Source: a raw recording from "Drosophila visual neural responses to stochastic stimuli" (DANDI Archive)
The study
The authors altered ion channel expression in single cell types of the fly motion-detection circuit to ask how the timing of excitatory and inhibitory inputs sets the speed tuning of direction-selective T4 (light edges) and T5 (dark edges) cells. T4 receives excitation from Mi1 and Tm3 and inhibition from Mi4 and CT1.

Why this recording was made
It is one of many from different genotypes; nobody chose it for what it shows. A living female fly with RNAi against the potassium channel slowpoke in Tm3 was imaged by two-photon microscopy (930 nm) in the optic lobe. T4 and T5 carry GCaMP6f, brighter as calcium rises. Left: fluorescence. Right: change from baseline (dF/F against each pixel's 25th percentile in the clip; black -41.8%, white +400.4%). The clip covers 0 to 59.69 s, 195 frames, each averaging 4 raw frames (780 of 12762; stated rate 13 Hz, though the series header says 3 Hz). Smoothed 1 px, enlarged 2x; scale not recorded. Visual stimuli were used, but which and when is not stored. Stripes or uniform flicker are probably stray stimulus light; prior motion correction can leave black margins and jumps.

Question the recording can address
Does T4/T5 calcium change during the clip, and if so, where and when?

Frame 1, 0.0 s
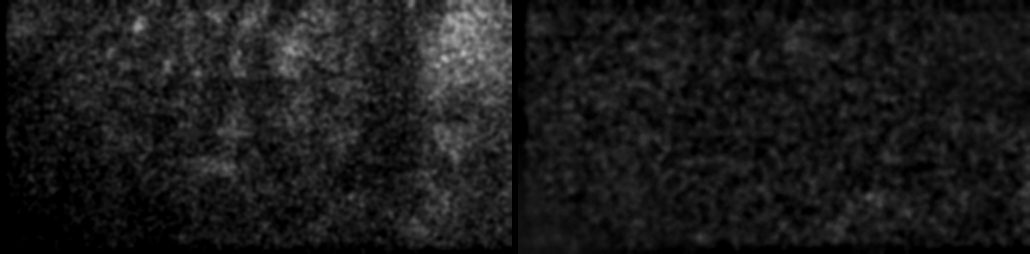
T4 and T5 neurons are the first direction-selective cells in the fly's motion pathway. T4 dendrites in the medulla compare light-edge signals from neighbouring points in visual space, with Mi1 and Tm3 supplying excitation and Mi4 and CT1 inhibition. T5 does the equivalent for dark edges in the lobula. Both send axons to the lobula plate, where terminals are layered by preferred direction. When the inputs align in time, the cell depolarises, calcium enters and GCaMP6f brightens. Here RNAi targets slowpoke, a calcium-activated potassium channel, in Tm3. Losing it probably changes how Tm3 repolarises, and so the timing of excitation reaching T4; T5 should be affected less directly, if at all.

At the start, the T4/T5 population is close to rest. The dF/F map shows only fine speckle, with no patch of neurites standing clearly above baseline, so the uneven fluorescence mostly reflects how much labelled membrane and resting calcium each region holds. A dense, bright mass lies at one edge, separated by a dim gap from fainter, patchy neuropil that may be axon terminals, though the frame cannot settle which layer it is. Quiet cells could mean no stimulus, or one that does not drive them.

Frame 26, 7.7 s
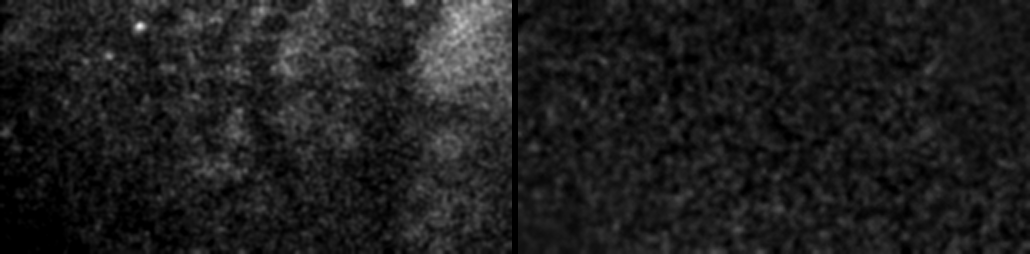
The T4/T5 population stays near rest through these 7.7 s. The dF/F map keeps the same fine speckle, and no patch of neuropil brightens and holds above it. A slightly lighter map around 1.2 s fades by the next views and follows no anatomical pattern, so I would not call it a response. The dense mass, the patchy neuropil and one small bright spot, perhaps a neurite or varicosity, keep roughly their places, with only small shifts that fit slight brain motion.

In other work, T4 and T5 respond weakly to static scenes and strongly to edges moving their preferred way, so this quiet probably means no effective motion reached these cells, though the stimulus is unknown. Knocking down slowpoke in Tm3 has evidently not produced large, spontaneous calcium bursts here. A steady rise in resting calcium would be hidden, because each pixel is compared with its own baseline.

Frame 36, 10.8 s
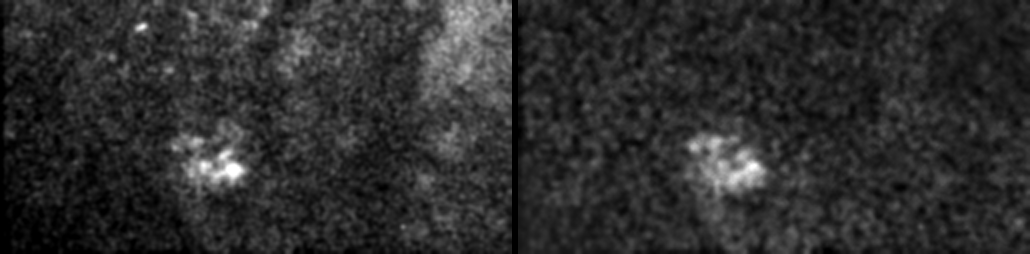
T4/T5 neurons now respond with strong, local calcium signals that shift through the neuropil. A long, thin neurite and a short oblique one brighten from about 8.3 to 8.6 s and peak near 9 s; the oblique one outlasts the other, fading only by 10.5 s. A cluster of processes then lights up at the edge of the imaged neuropil by 9.8 s and strengthens by 10.2 s. At 10.8 s the strongest calcium is in a neighbouring clump of knobbly processes farther in, several-fold above baseline, with only a faint tail where the earlier activity was. The small bright spot and the dense mass hold their places, so tissue drift does not explain the shift.

A diffuse background also climbs from about 8 s, even in the dim gap, so it is probably stray light from a brightening screen. Neighbouring columns view neighbouring points in space, so the sequence probably reflects a moving edge, and the rising light suggests a light edge. In other work T4 responds to light edges and T5 to dark ones [PMC5582866], so T4 is the likelier source, although cell type is not labelled. Motion responses evidently persist with Tm3 slowpoke knockdown if the drive is visual; any timing change needs a control.

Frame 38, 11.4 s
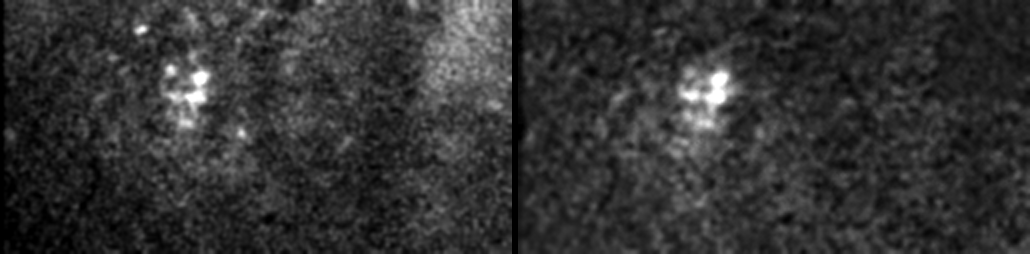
T4/T5 activity moves on to the next group of processes, farther from the edge where it began and in the same direction as before. By 11.1 s the clump that dominated at 10.8 s has largely faded, while its neighbours beyond it brighten, including a short oblique neurite and, more weakly, a thin process trailing back. By 11.4 s that thin process has faded too, and a tight set of knobs still farther along carries the strongest calcium so far, with the brightest reaching about the +400% limit of the dF/F map.

Each group is bright for only a few tenths of a second, so calcium entry probably stops soon after the drive passes, and GCaMP6f's own decay sets part of that fade. The orderly progression strengthens the moving-stimulus reading over unrelated local events. The small bright spot stays put, so the tissue is not drifting. The uneven knobs suggest several varicosities or neurites responding unequally, or crossing the focal plane differently.

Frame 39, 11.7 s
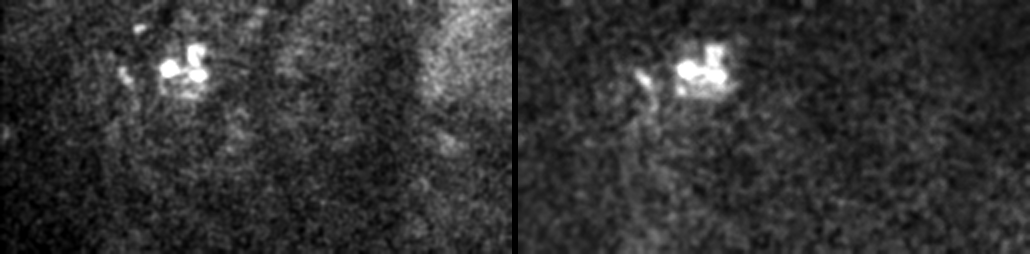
T4/T5 calcium activity steps onward again, into processes just beyond those active at 11.4 s. The lower knobs of that group fall to a weak band, one upper knob stays bright, and its faint neighbour rises to the top of the dF/F range. Farther along, another process lights up. The same knob going from faint to bright while the small reference spot holds its place shows recruitment of new neurites, not sliding tissue.

The overlap between waning and rising knobs probably combines GCaMP6f's slow decay with neighbouring cells sampling overlapping points in space, as expected if a moving edge is the drive. With the map saturated, I cannot say which knob responds most.

A short oblique neurite with a faint, thin tail also brightens to one side of the cluster. It may be a branch of an active cell passing through the focal plane, or a separate cell driven at the same moment; no visible link settles this.

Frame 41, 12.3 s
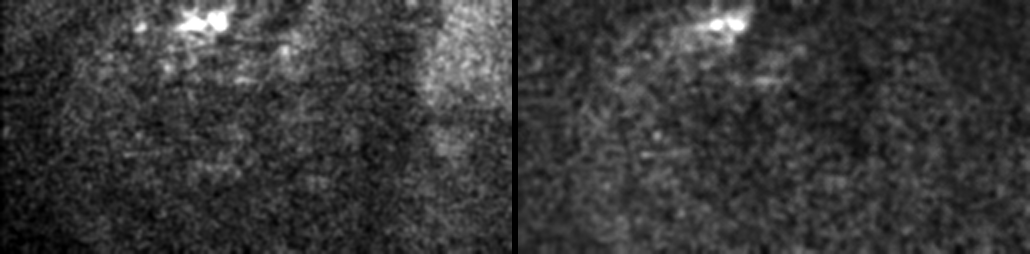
T4/T5 activity moves on again, to neurites close to the edge of the imaged field opposite where the sequence began. At 12.0 s, one knob from 11.7 s is still bright, its lower neighbour has nearly faded, and new knobs farther along light up, the leading one joined to the group by a thin bright link. That link could be one neurite joining varicosities, or neurites overlapping in the focal plane. By 12.3 s two of the farthest processes dominate: one was already bright, the other has risen from a dim band. The small reference spot holds its place, so the signal passed between neurites.

The knobs behind fall from strong signal to near baseline in about 0.3 s. My earlier note probably leaned too much on slow GCaMP6f decay to explain the overlap; continued calcium entry through overlapping inputs may matter more. The side neurite also fades, as if its drive ended. Any onward spread would leave view. Faint streaks at 12.3 s are probably motion within the scan.

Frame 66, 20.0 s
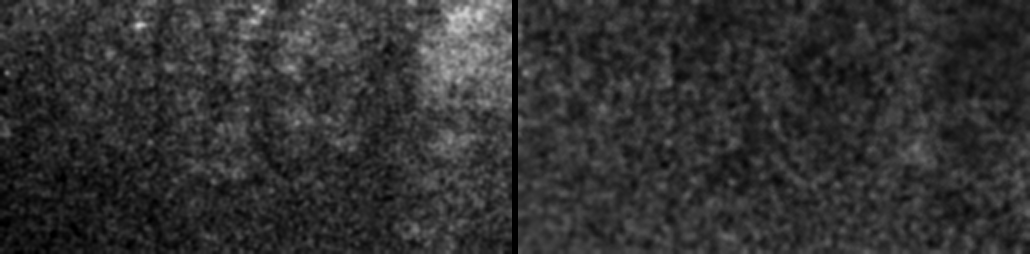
T4/T5 neurons fall back to rest after the wave of activity. The two processes that dominated at 12.3 s are near baseline by 13.5 s, and none of the groups recruited earlier fires again through 20.0 s, when no neurites stand above the speckle. The small bright spot and the dense mass are still in place, so the active neurites went quiet; the tissue did not leave the focal plane.

From about 13.2 to 14.2 s an oblique band glows in one corner, where thin fibres run. Its brief, local rise suggests fibres responding partly out of view or focus, although it lacks the knobby texture of the earlier responses.

The whole field, including the dim gap, meanwhile stays roughly 40 to 55% above its resting level. This probably is stray light from a screen left bright after a light edge passed. If so, the cells are silent in steady light, as expected of motion detectors that need the edge itself. Motion in their non-preferred direction could also go unseen. With Tm3 slowpoke knocked down, no sustained after-discharge is visible, though sub-second changes in timing could still exist.

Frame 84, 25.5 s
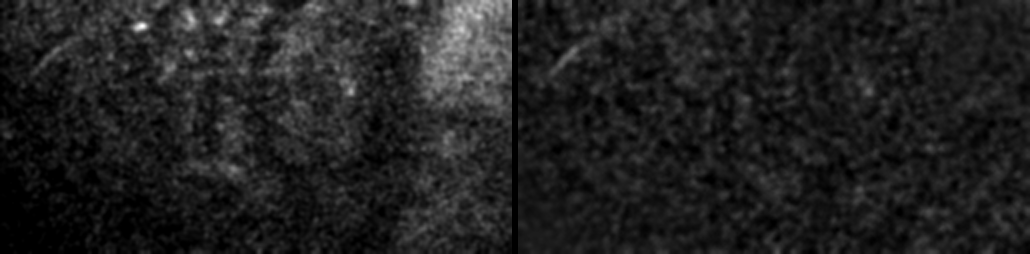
T4/T5 neurons respond a second time, after staying near rest through 21.8 s, and activity again crosses the neuropil group by group. At 22.8 s a compact cluster of processes carries strong calcium, with a weaker patch beside it. By 23.4 s knobs nearer the reference spot have taken over, and by 23.7 s a looser chain reaches toward the field edge. At 24.3 s the leading knobs at that edge reach the top of the dF/F range, and at 24.6 s a pair there is still nearly threefold above the background. The reference spot and dense mass hold their places, so calcium shifted between neurites.

The wave follows the same strip of neuropil, in the same direction, as the first, and the last knobs are among those that ended it. This time the diffuse background falls, from a plateau near 20 s to rest by about 25.5 s. The screen was therefore probably darkening, as a dark edge moving the same way would make it, which favours T5. In other work, T4 and T5 cells of the same preferred direction end in the same lobula plate layer [PMC6361130], so a shared strip fits.

At 25.2 to 25.5 s a thin, curved neurite brightens away from this path, on the side opposite the dense mass. It may be a separate cell's axon or branch.

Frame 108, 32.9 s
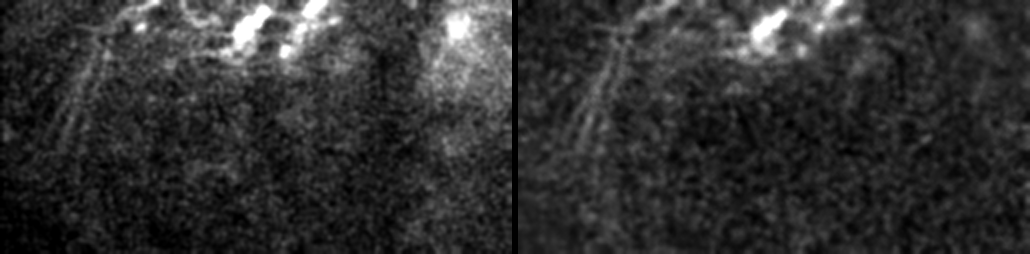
T4/T5 neurons respond a third time, after several seconds near rest. The curved neurite from 25.5 s is silent by 26.8 s, and the population stays quiet through 31.7 s apart from a weak, brief patch near 29.2 s, which coincides with a small tissue shift. Calcium rises first at the very edge of the field nearest the reference spot at 32.3 s and is strong there by 32.6 s. By 32.9 s a broad set of knobby processes just inside that edge is active, with the central clump reaching the top of the dF/F range. The reference spot is still in place, so this is activity, not drift.

This wave starts at the edge where the first two ended, so it is already moving the other way. The diffuse background climbs with it, so the screen was probably brightening, which points to a light edge with reversed motion and so to T4.

Several thin, roughly parallel neurites also brighten on the side opposite the dense mass. They are probably axons or fine connecting fibres, active together; calcium may enter along them or spread from more active compartments. A patch inside the dense mass brightens at 32.6 s, with only a modest dF/F because its resting signal is high.

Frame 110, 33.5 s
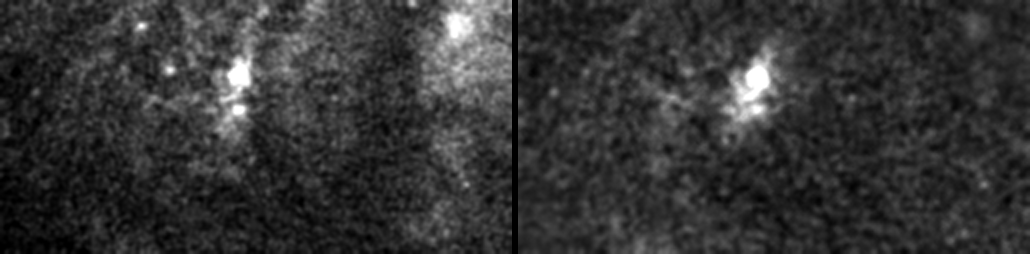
T4/T5 activity now passes from the field edge into deeper neurites, one group after another. By 33.2 s the clump that dominated at the edge has shrunk to a chain of knobs reaching farther in. By 33.5 s the chain's outer part is nearly silent, its innermost strong knob has become the brightest, and another knob has lit just beyond it. The reference spot stays fixed, so calcium is rising in new neurites while the tissue holds still.

This travel is opposite to that of the first two responses, and it runs along a neighbouring strip of neuropil, with little overlap. In other work, opposite directions are served by T4/T5 subtypes that end in adjacent lobula plate layers, 1 beside 2 and 3 beside 4 [PMC5582866]. The two strips are therefore probably two such layers, each driven by the edge direction it prefers.

The parallel thin neurites fade by 33.2 s and are nearly lost by 33.5 s, so they follow the early, edge-side activity. They may be axons of those same cells, though no link is visible. A thin branched process beside the chain appears as they fade. The patch in the dense mass outlasts each local group, so it belongs to a slower signal than the passing wave.

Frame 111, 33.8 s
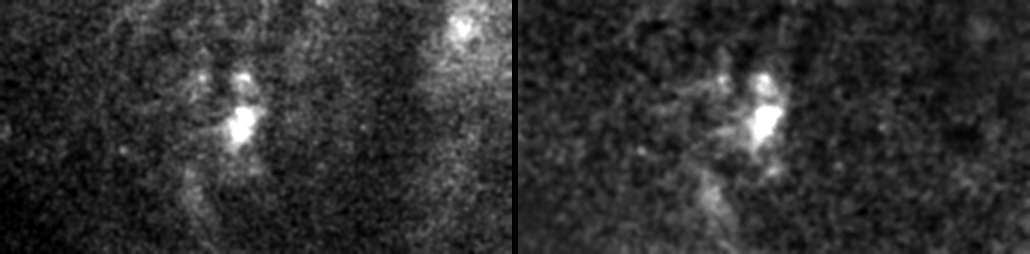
T4/T5 activity takes another step deeper within the third response. The inner knob that dominated at 33.5 s drops to a small, weaker remnant, while the knob just beyond it grows into a broad clump at the top of the dF/F range. This previously weaker knob sits at the near end of the new clump, so calcium probably rises in processes already partly driven as well as in new ones beside them. That fits an edge reaching the next cells before it has fully left the last.

A small knob also lights to one side, with a faint thin process, and a dim elongated neurite appears still farther along. It may belong to cells next in the sequence, or to a separate axon; no link is visible.

The reference spot is not clear here, and the dense mass has shifted slightly. A small change in focus could therefore alter brightness, but the shift is much smaller than the step in activity.

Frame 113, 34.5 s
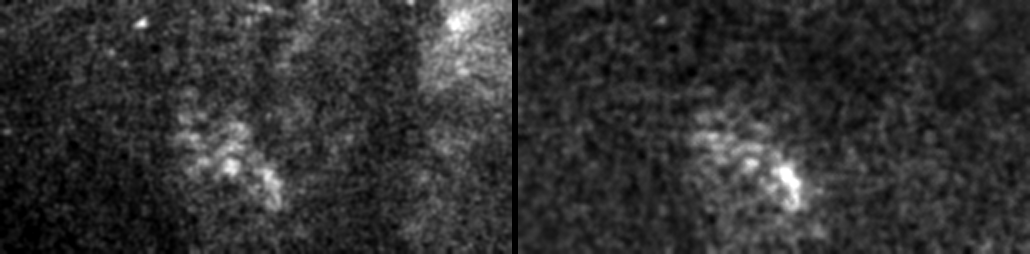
T4/T5 activity keeps moving deeper, but with less strong calcium by the end of this interval. At 34.2 s the clump that dominated at 33.8 s narrows while processes just beyond it light up, so old and new groups are bright together. By 34.5 s that clump has collapsed and a short, elongated process farther along is the strongest. A loose scatter of weaker knobs lies behind and beside it. Those knobs may be cells at the margin of the same stimulus, or branches with partial drive.

At 34.2 s a faint arc of neurites bends around a dark patch, probably an unlabelled profile such as a large neurite or trachea; the arc has lost its shape by 34.5 s.

The reference spot reappears at 34.2 s, so its absence at 33.8 s probably reflects a brief focus change, and the dim elongated neurite seen then need not have been a next step in the sequence. The advance from 34.2 to 34.5 s, with the spot steady, is safer evidence for sequential recruitment.

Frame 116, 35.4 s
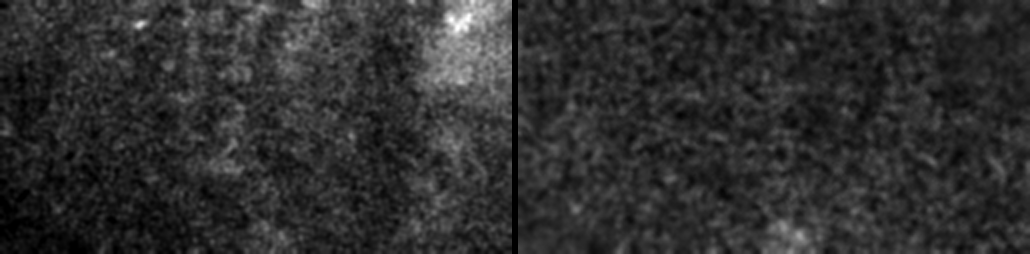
T4/T5 activity completes its passage through the neuropil and leaves the field, ending the third response. By 34.8 s calcium in the elongated process has retreated to its far end, while a weaker patch lights beyond it. By 35.1 s that process is near baseline and the patch is the main activity; at 35.4 s only a weak trace remains at the field's edge. The reference spot holds its place, so the neurites themselves went quiet.

The scattered knobs behind the front do not simply fade: at 34.8 s a compact pair is still active, then collapses within 0.3 s. These cells may be driven later or longer than their neighbours. Their modest dF/F despite bright fluorescence suggests a higher resting signal.

The crossing took about 3 s, close to the first but in the opposite direction, so an edge of similar speed probably swept back the other way. The diffuse background rose during both, consistent with light edges each time. No after-discharge is visible, although Tm3's own timing cannot be read from this.

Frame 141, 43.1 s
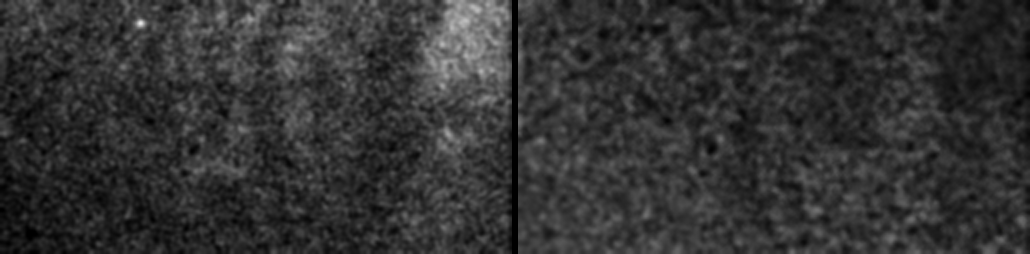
T4/T5 neurons return to rest after the third response, except for one late neurite. At 36.0 to 36.9 s a long, thin process brightens modestly on the side opposite the dense mass, with a fainter strand beside it that seems to meet it at one end, while only a trace of the last active patch remains at the field's edge. It is at baseline by 37.8 s, and nothing local stands above the flicker through 43.1 s.

A curved neurite also lit on this side at 25.5 s, late after the second response, and a thin neurite in much the same place lit before the first. The process may be an axon whose cell views a point reached at another time by the same edge; one view cannot give its direction.

The whole field stays about 40% above its resting level, probably stray light from a screen left bright, so the cells again ignore steady light. The core of the dense mass, which brightened with the third response, declines only over several seconds, although the reference spot stays put. A milder swelling followed the first brightening, so slow calcium there, perhaps tied to light level, is more likely than chance refocusing. The quiet neuropil again shows no sustained after-discharge with Tm3 slowpoke knocked down.

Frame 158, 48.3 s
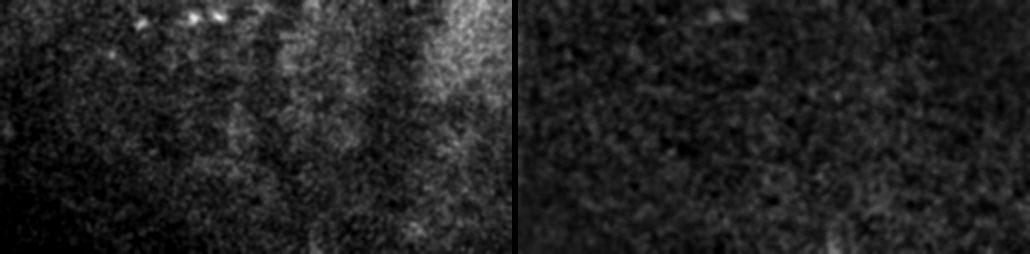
T4/T5 neurons respond a fourth time, and the activity again crosses the neuropil group by group. After rest through 44.0 s, calcium rises at the edge nearest the reference spot from 44.6 s, and knobs just inside it peak at 45.2 s. The strongest activity is in a mid-field cluster at 46.2 s, then in a patch at the opposite edge at 47.1 s, nearly gone by 48.3 s. This crossing of roughly 2.5 s runs in the same direction, and along the same strip, as the third response.

This time the diffuse background falls, back almost to rest by 48.3 s. The screen was probably darkening, so a dark edge moving the same way as in the third response, driving T5, is the likeliest cause.

A long, thin neurite, probably an axon, lights with the mid-field cluster, is clearest at 47.1 s and leaves a faint trace at 47.4 s.

A pair of knobs beside the reference spot fires as the wave starts, at 45.2 to 45.5 s, falls back, and rises again weakly by 48.3 s. The same knobs were strongest as the first and second waves ended. Their double, weaker response to opposite motion may be a non-preferred response, or a separate local drive.

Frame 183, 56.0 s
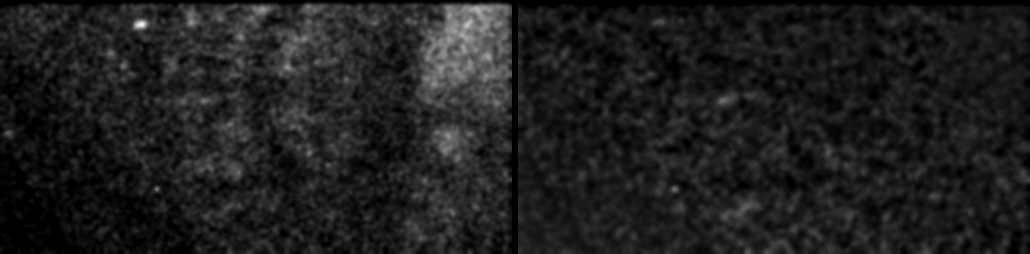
T4/T5 neurons return to rest after the fourth response and stay there for most of this interval. The pair of knobs beside the reference spot, active at 48.3 s, is silent by 49.5 s, so its second rise lasted only a second or two, and the last patch at the opposite edge is nearly gone too. From 50.8 to 54.8 s no neurites stand above the flicker. The diffuse background has also sunk to its resting floor, probably a dark screen, so the cells are as silent in steady dark as they were in steady light. With Tm3 slowpoke knocked down, a fourth response has again ended without visible after-discharge.

At 56.0 s a short process in mid-field and a looser patch deeper in the neuropil brighten weakly. They may be the first cells of a fifth response, since earlier ones came roughly 10 to 13 s apart and isolated neurites lit before the first wave. But the signal is barely above flicker, and the edge where the first wave began is quiet. A black margin also appears from about 54.2 s, marking a motion-correction shift, so slight tissue movement could contribute.

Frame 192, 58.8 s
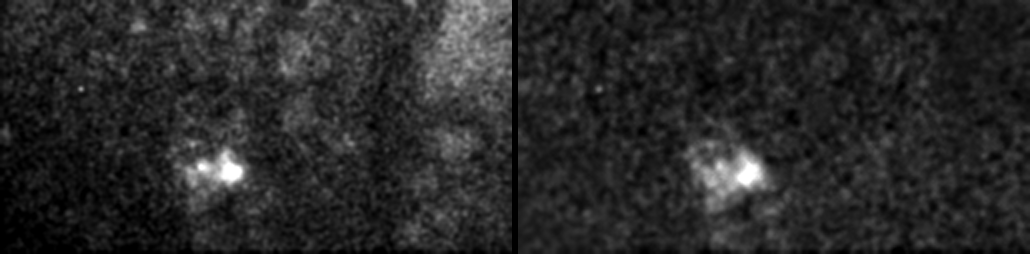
T4/T5 neurons respond a fifth time, in two phases. First, an oblique neurite near the reference spot lights by 56.6 s and a long, thin one joins it by 56.9 s, with weak, angular processes deeper in. All are nearly silent by 57.8 s. The long, thin one sits where a neurite lit 48 s earlier, before the first wave, so it may be an axon driven early by the same stimulus. The weak patches at 56.0 s thus belong to this prelude.

The main response then begins at the edge opposite the reference spot, faintly at 57.8 s. By 58.5 s knobs farther inside are active, and by 58.8 s one neighbouring clump reaches the top of the dF/F range. This runs opposite to the third and fourth responses and returns to the strip used by the first. At 58.8 s nearly the same knobs are bright as at 10.8 s, and the diffuse background is rising again. So the same stimulus, probably a light edge exciting T4 cells of one preferred direction, has probably come round again after a cycle of four.

The reference spot dims, suggesting slight refocusing, but the dense mass holds its place and the local rise is too large for that alone.

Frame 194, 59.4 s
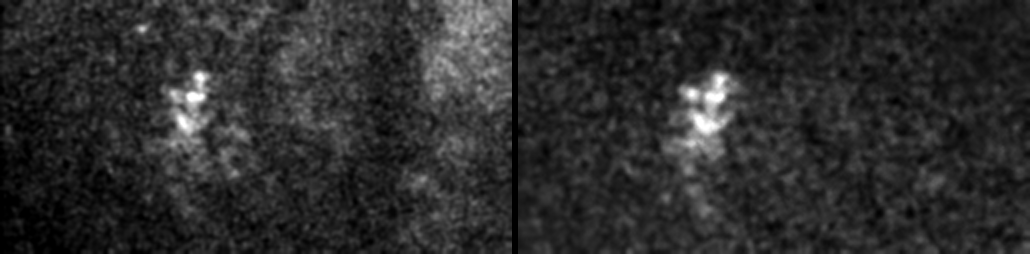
T4/T5 activity advances group by group toward the reference spot, so the fifth wave travels as the first two did. By 59.1 s the clump that dominated at 58.8 s has collapsed to two smaller knobs, while two neighbouring groups farther along light up, the nearer at the top of the dF/F range. By 59.4 s that nearer group has dropped to a weak band, the farther one stays strong, and new knobs shine beyond it. The reference spot is clear again and stays put, so its earlier dimming was probably brief refocusing, and tissue drift does not explain the advance.

These two steps closely repeat those at 11.1 and 11.4 s, in largely the same knobs and the same order. Such reproducibility argues for a repeated visual stimulus and against spontaneous spread between neighbouring cells.

Each group again stays strong for only a few tenths of a second. A faint chain trails behind, probably GCaMP6f decay or weakly driven, partly out-of-focus neurites. The response is still under way, so its full course, and any effect of Tm3 slowpoke knockdown on timing, remains unresolved.

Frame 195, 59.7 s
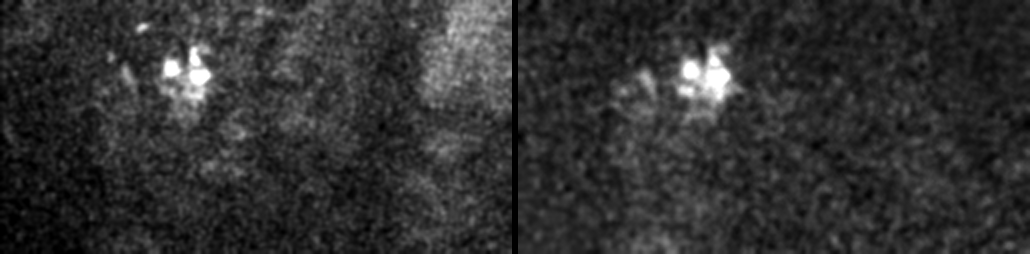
T4/T5 activity takes one more step toward the reference spot, and calcium is still high when the clip ends. The nearer group that was strong at 59.4 s falls to a weak band within 0.3 s. The modest knob at the front of the chain grows into a clump at the top of the dF/F range, and a round knob beside it lights where little signal stood before. Another knob shows only partial decline. The reference spot stays put, so calcium is rising in new neurites and in some already partly driven, as expected if an edge reaches the next cells before fully leaving the last.

A short oblique neurite to one side also brightens weakly, as it did at 11.7 s when the same knobs were active, so it is probably driven by the same stimulus.

T4/T5 calcium thus changes in five brief, spatially ordered responses separated by rest. The first, second and fifth share one strip of neuropil, and the third and fourth a neighbouring strip with the opposite travel, so different neurites mainly serve the two directions, probably in adjacent lobula plate layers. Without logged stimulus timing and matched controls, these responses cannot show how Tm3 slowpoke knockdown alters speed tuning.

